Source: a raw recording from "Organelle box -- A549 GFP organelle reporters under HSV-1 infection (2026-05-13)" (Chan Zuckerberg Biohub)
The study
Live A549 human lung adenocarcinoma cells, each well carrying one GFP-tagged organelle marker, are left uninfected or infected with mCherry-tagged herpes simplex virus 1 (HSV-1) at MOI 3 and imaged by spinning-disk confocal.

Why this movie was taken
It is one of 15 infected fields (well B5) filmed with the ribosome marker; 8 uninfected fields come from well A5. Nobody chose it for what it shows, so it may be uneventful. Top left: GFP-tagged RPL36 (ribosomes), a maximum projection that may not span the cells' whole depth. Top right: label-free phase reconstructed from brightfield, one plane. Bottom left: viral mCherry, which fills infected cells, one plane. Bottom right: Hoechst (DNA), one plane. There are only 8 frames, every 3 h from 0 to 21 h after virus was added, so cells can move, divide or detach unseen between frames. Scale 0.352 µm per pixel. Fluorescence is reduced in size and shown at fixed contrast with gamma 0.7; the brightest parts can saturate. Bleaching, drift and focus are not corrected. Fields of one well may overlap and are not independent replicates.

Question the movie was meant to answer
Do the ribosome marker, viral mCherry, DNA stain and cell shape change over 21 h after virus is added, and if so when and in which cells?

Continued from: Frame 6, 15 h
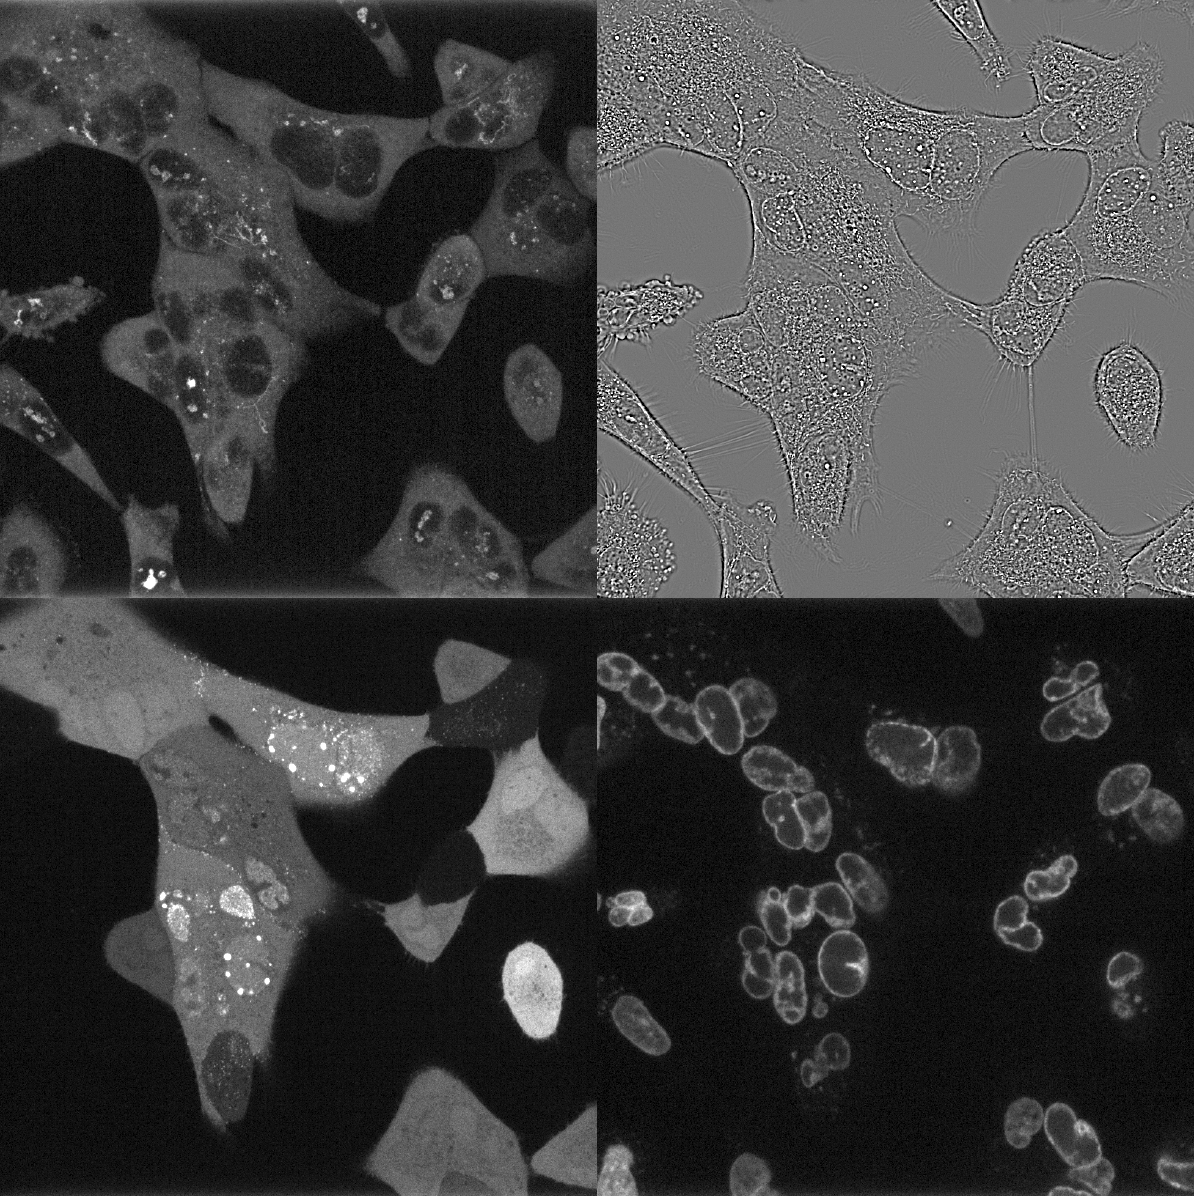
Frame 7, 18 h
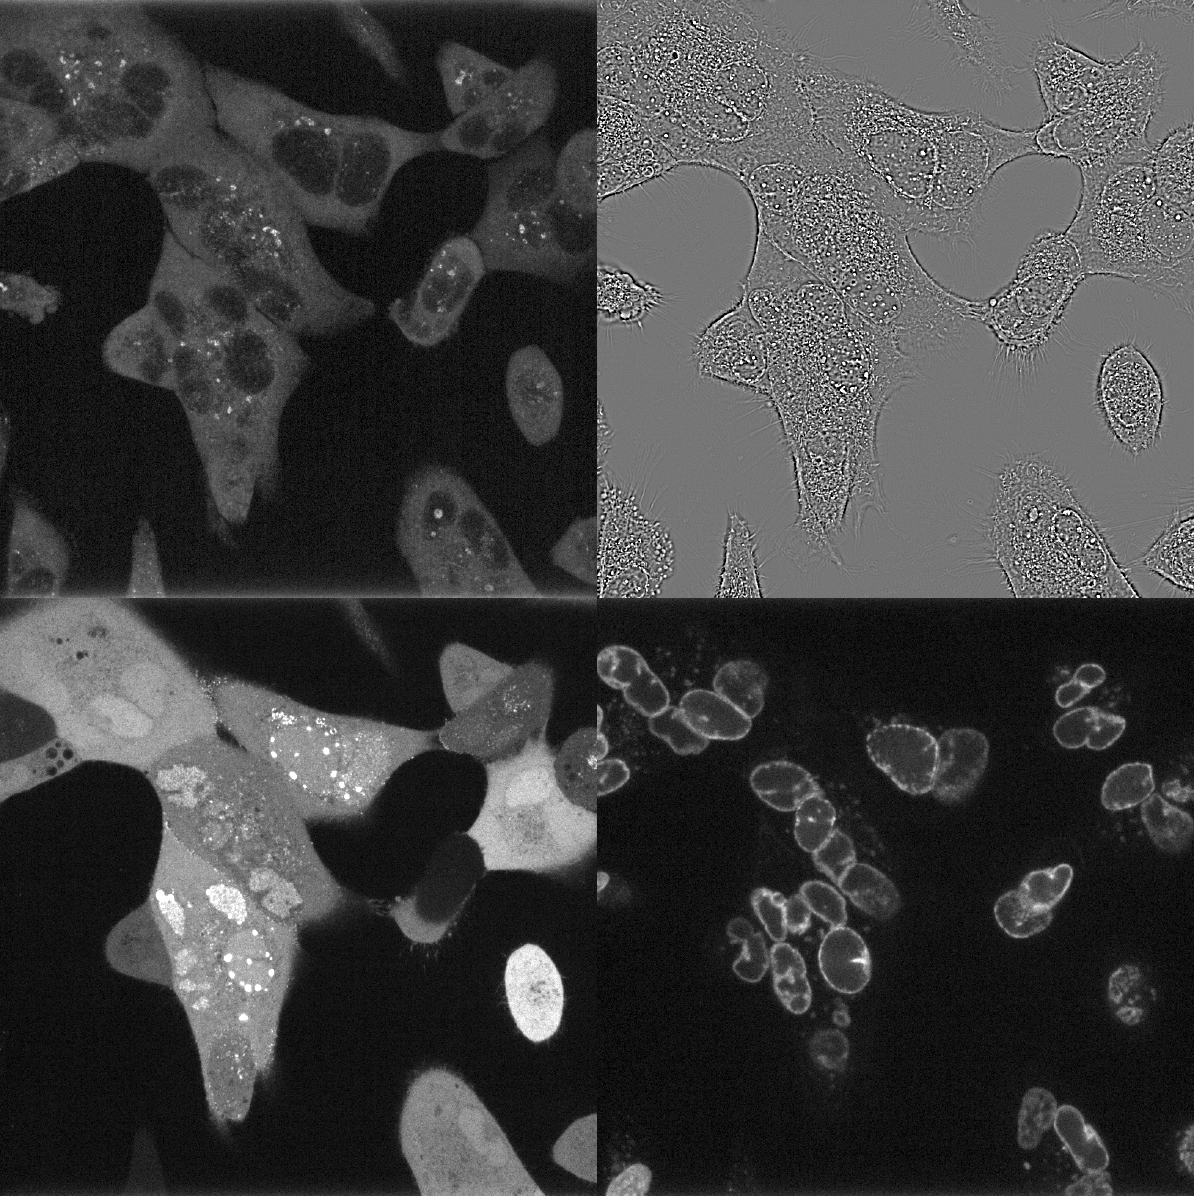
HSV-1 is still filling nuclei with viral protein, and the stages of infected cells are converging. In the upper central syncytium, nuclei that were only faintly marked at 15 h now hold dense, granular mCherry, probably expanding replication or capsid-assembly zones. The wedge and the large central nucleus instead keep discrete bright dots around their edges, so viral protein is organised differently between nuclei. Cells at the central tip and upper right have brightened strongly, and at least three others, one beside the upper-left syncytium, one at the top edge and a slender one at the lower edge, have first risen above background. This fits delayed or secondary infection.

Nucleolar loss continues: the lower-right cell's large RPL36-rich nucleoli have shrunk to one small bead, while cytoplasmic ribosome signal persists. The oval cell beside the gap has also lost nucleolar brightness, although its mCherry is only just above background, so nucleoli can fade before the reporter is bright. The perinuclear RPL36 strands have largely given way to specks.

In the brightest, rounded cell at the right, Hoechst has broken into clumps without a smooth rim, perhaps nuclear breakdown.

A sharp mCherry step and a dark RPL36 seam still divide the two central syncytia.

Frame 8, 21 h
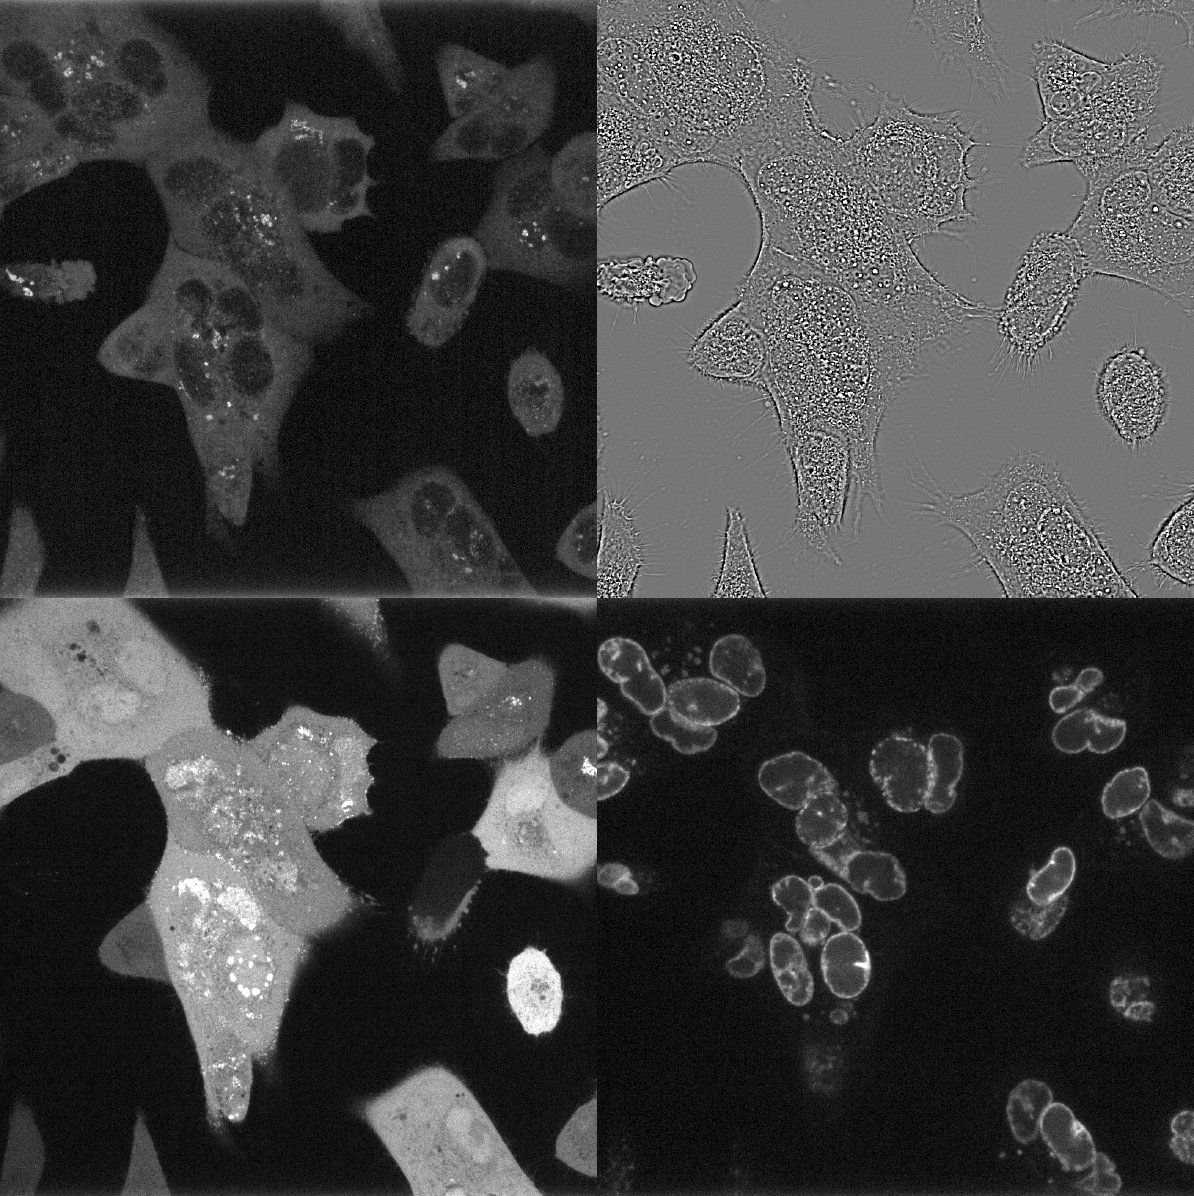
HSV-1 protein keeps accumulating, and late-starting cells are catching up. mCherry has roughly doubled in the cell beside the upper-left syncytium and risen further in one slender cell at the lower edge, while a second slender cell has newly become positive, which fits delayed or secondary infection. Of the two central syncytia, the dimmer one has gained proportionally more cytoplasmic mCherry, softening the step between them. A boundary is still visible, so fusion is not shown.

The upper wedge has lost its tether to the right-hand cells and contracted against the central cell, leaving a spiky edge that suggests retraction. Its large perinuclear mCherry dots have mostly given way to finer ones, perhaps by dispersal or a focus shift, while the large central nucleus keeps its ring of dots.

The lower-right cell has lost its last RPL36 nucleolar bead, yet has spread further. The oval cell, still only faintly mCherry-positive, now has a mostly dark nucleus with a sharp Hoechst rim, so nuclear remodelling can run ahead of the reporter. A blebbing cell at the left edge stays near mCherry background and keeps RPL36-bright bodies, probably nucleoli. RPL36 persists in the cytoplasm, with brighter perinuclear clusters. Most infected cells remain attached, without obvious lysis.

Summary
A549 cells assemble 60S ribosomal subunits in nucleoli and export them to the cytoplasm. RPL36 showed both pools at 0-3 h. By 6 h, before any visible mCherry, many cells had retracted and nucleoli were smaller and more jagged. Uninfected fields from another well instead kept spreading, dividing and holding compact nucleoli for 21 h. By 9 h, faint mCherry marked a minority of cells. Chromatin-poor cavities in at least seven nuclei, two with mCherry puncta, fit viral replication compartments, and multinucleate cells suggested fusion driven by viral glycoproteins.

By 12 h, mCherry filled about half the cells. By 15 h, many infected nuclei had lost bright nucleoli and kept Hoechst mainly at the rim. Viral protein then accumulated in granules or dots in and around nuclei, while late-starting cells joined at 18-21 h. RPL36 remained in the cytoplasm, so existing ribosomes seem to outlast visible nucleolar assembly sites, although the movie measures neither assembly nor translation. Most infected cells stayed attached at 21 h and some re-spread; one oval cell was only faintly mCherry-positive, and a blebbing cell at the left edge stayed near background.

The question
Largely answered. All four readouts changed. Shape changed first, widely, at 6 h: the sheet shrank from about 85% of the field at 3 h to 57% at 9 h and 41% at 21 h, while two uninfected fields grew from about 55% to 85%. mCherry appeared at 9 h and rose through 21 h in most cells still in view. Hoechst cavities appeared at 9 h, mostly in mCherry-positive cells, and rim-like chromatin was widespread by 15 h. RPL36 nucleoli became smaller and more jagged at 6 h, faded in the most advanced nuclei by 9-12 h, and were mostly lost at 15-21 h. Cytoplasmic RPL36 dimmed by about 40%, against 16-21% in the uninfected fields, so bleaching alone does not explain it; dilution or ribosome loss could add.

The 12, 15 and 21 h frames show this best, and another field of the well follows the same course. The link to mCherry is strong but loose in timing, since the oval cell and a small cell at 9 h remodelled their nuclei with little mCherry. Three-hour gaps, single-plane views and controls from a different well limit timing and cause.

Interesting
1. Nuclei in one cytoplasm progress at different rates. In the upper wedge at 12 h, one nucleus is emptied of chromatin while its neighbour keeps a nucleolus, which is lost by 15 h. Its two cells had probably fused by 6 h. Nucleolar loss may need a local viral trigger, or fusion may have joined cells at different stages. The asynchrony is fairly certain, its cause is not. Faster imaging with labelled viral genomes could separate these.

2. Replication compartments may coalesce, as they do in other work [PMC6546242]. Chromatin divides the large central nucleus into cavities at 12 h, and only a spike remains at 15 and 21 h. Confidence is moderate, because a different optical section could look similar. Z-stacks with labelled ICP8, a replication-compartment protein, would test it.

3. RPL36 gathers in perinuclear strands at 15 h and clusters by 21 h, as nucleoli vanish. These could be ribosomes being degraded, protein aggregates or rearranged membranes. In other work, HSV-1 draws ribosomal proteins into nuclear chaperone-rich domains and cells lose 60S subunits [PMC12204162], but most structures here lie outside nuclei. Strands also occur in another infected field; some uninfected cells gain specks, so specks alone are not specific. Lysosome and ribosomal-RNA labels would help.

